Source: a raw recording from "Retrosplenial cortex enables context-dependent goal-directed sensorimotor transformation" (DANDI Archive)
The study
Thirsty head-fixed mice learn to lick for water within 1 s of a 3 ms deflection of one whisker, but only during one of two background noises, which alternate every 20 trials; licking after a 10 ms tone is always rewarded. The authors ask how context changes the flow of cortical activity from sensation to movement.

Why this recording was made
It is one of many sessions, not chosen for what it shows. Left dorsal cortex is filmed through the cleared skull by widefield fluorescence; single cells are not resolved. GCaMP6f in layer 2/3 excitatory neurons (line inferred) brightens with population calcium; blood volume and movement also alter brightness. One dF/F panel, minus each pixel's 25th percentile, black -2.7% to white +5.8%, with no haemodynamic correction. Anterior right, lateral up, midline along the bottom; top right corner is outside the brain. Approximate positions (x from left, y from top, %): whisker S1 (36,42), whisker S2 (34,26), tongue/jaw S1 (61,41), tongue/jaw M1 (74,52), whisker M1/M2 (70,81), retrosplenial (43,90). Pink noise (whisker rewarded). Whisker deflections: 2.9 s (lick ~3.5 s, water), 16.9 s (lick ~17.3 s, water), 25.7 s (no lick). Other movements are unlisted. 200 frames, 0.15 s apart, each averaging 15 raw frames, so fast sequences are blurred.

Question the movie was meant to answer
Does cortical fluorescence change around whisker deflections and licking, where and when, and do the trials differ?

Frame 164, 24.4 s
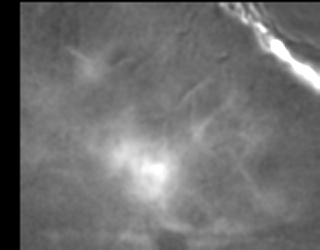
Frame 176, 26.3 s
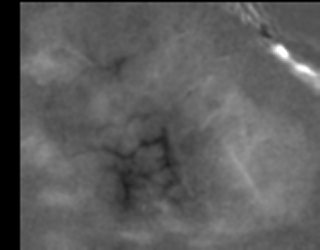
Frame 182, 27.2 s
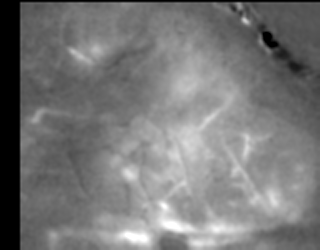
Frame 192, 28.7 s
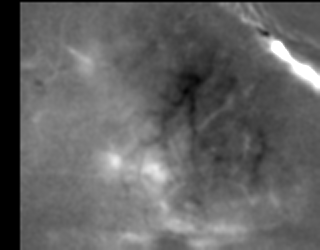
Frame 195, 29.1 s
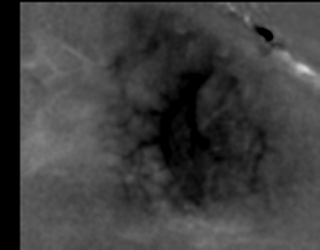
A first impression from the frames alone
A distal, looped arterial network dilates while the large lateral trunk does not visibly darken. Seen: at 26.3-26.4 s a dark polygonal network appears over the territory that was intensely bright at 24.1-25.5 s, and the lateral trunk that dominates at 5.1, 19.1 and 28.9 s stays near baseline. Inference: distal pial branches, perhaps including collaterals between arterial territories, dilated locally. Established knowledge: dilation can be conducted upstream along vessel walls, so sparing of the trunk is notable. It suggests conduction failed, was too weak, or was opposed by an already active trunk tone. It is the clearest case here of a blood response mapped to preceding local firing.

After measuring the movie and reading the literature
Brain-surface vessels darkened over active cortex, not upstream
Once in a half-minute film of a mouse's brain, small surface vessels over probable limb cortex darkened strongly after a long burst of activity while the upper part of the large vessel joining them darkened half as much or less, as if blood supply had risen locally.

Not testable here: vessel diameter, flow direction, haemoglobin, and pharmacology. So dilation and its cause are inferred. What is seen is one strong event in one mouse.

Blood absorbs the light used to see GCaMP, so a widening surface vessel should appear dark. A GFP mouse, without a calcium signal, shows the same dark trees, and published GFP work supports the mechanism. At 26.3 s a thin dark network covers probable limb cortex after that region had been bright for over 2 s. Its contrast falls from +0.44% to -0.81%. Sideways movement is excluded by a control: a simulated 1 px shift scores near -0.9 on a derivative test where the event scores near zero.

The first reader said the trunk did not darken. That is half right. The lower trunk darkens clearly in every mask set (0.73-0.91), while the upper trunk changes by 0.04 to 0.55 depending on how its pixels are chosen. Upper-trunk change is about half the branch change or less at 26.3 s with all masks. It is also small at 13.5 s, and at 5.1 s with one source of masks, so distal weighting is not unique to this moment. The closed loops are mostly an impression: a planted ring is detected at every threshold, the real network gives a hole only at the most lenient one.

The simplest reading is local: vessels darken most where cortex was most active. Preceding activity along the path rises from 1.1% laterally to about 2.6% distally. This removes the need for failed conduction, but it also means these data do not show conduction. My earlier appeal to smooth decay is withdrawn, since one path shows a plateau then a rise and the other is irregular, and half-fall times are not in upstream order. Nearby published work in awake mice reports dilation decaying over more than 1 mm from activity, consistent with this event but not tested by it.

Evidence against simple coupling remains. Across five episodes, summed limb activity does not predict the vessel response, and the one channel mixes calcium with blood.

No event in five other movies is as distal-weighted (0 of 15 troughs), although 11 of the 15 lean medially. The searched parts of the source paper do not describe it. It is an ordinary local blood response, caught clearly once, and a caution for uncorrected imaging. Diameter or reflectance imaging with limb tracking over the session would test it.

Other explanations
1. Failed conduction or opposing trunk tone (first reader): about 0.08. For: the upper trunk changes little with some masks. Against: the lower trunk darkens, and activity was weaker laterally, so no failure is needed. Untested: pharmacology, diameter.
2. Residual brightness or uneven baseline hides trunk dilation: about 0.08. For: the lateral flank stayed at +0.58% or more while the limb flank reached -1.2%, and the upper-trunk fall varies from 0.04 to 0.55 with mask. Against: contrast is local, and the trunk shows plainly at 28.8 s.
3. Supply from anterior-cerebral collaterals: about 0.07. For: medial position. Against: darkening continues into the lower trunk. Flow direction is unknown.
4. Movement or focus residue: about 0.02. Against: positive control for a 1 px sideways shift. A pure focus change was not simulated.

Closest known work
Nearest, opened by keyword: PMC12337775, awake mice with GCaMP and haemoglobin imaging. Pial arteries dilate most near active cortex and dilation decays over more than 1 mm; gap-junction loss roughly halves the spread. Same: strongest response over active cortex, weaker upstream. Differs: visual cortex, controlled stimuli, many trials, diameter and haemoglobin measured. Left as new: only one spontaneous example over probable limb cortex, in the same vessels that showed other patterns within seconds.
PMC6286957, opened by keyword: forepaw-evoked pial dilation in anaesthetised rats; its introduction cites distal-to-proximal spread. Differs: evoked, drugs used.
PMC12119086, opened by keyword: GFP fluorescence falls as vessels widen; same contrast mechanism, no trunk/branch comparison in passages read.
Not opened, search openings only: PMC7481125, PMC8270975, PMC6026131.

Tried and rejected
Movement: rejected with a positive control. The older frame-170 template scored only 0.18-0.23 on its own derivative test, so that one was weak. Whisker deflection as trigger: darkening precedes it. Summed activity as sole predictor: fails. Closed loops: mostly not found, with positive control. 'Inverted only at 26.3 s' and 'gradual decay decides it': both withdrawn. The first report also said dark profiles are single centred troughs; that holds at 26.3 s for the posterior arm and distal branch, but the trunk top and anterior arm show no trough. The first noise estimate was degenerate and was replaced. Same-mouse registration peaked at 0.53, so those masks are approximate.
Making of the clip: per-pixel 25th-percentile subtraction shifts every frame equally and cancels in the changes I used, but it does create the look of a trunk 'at baseline'. Averaging 15 raw frames (0.15 s) and 0.8 px smoothing cannot make a vessel-shaped pattern lasting about 1 s, but they blur timing and width. Clipping at the trunk at 5.1, 18.9 and 28.8 s (18-29% of lateral vessel pixels) distorts those reference depths. The excerpt ends at 29.85 s, so event frequency in the session is unknown.

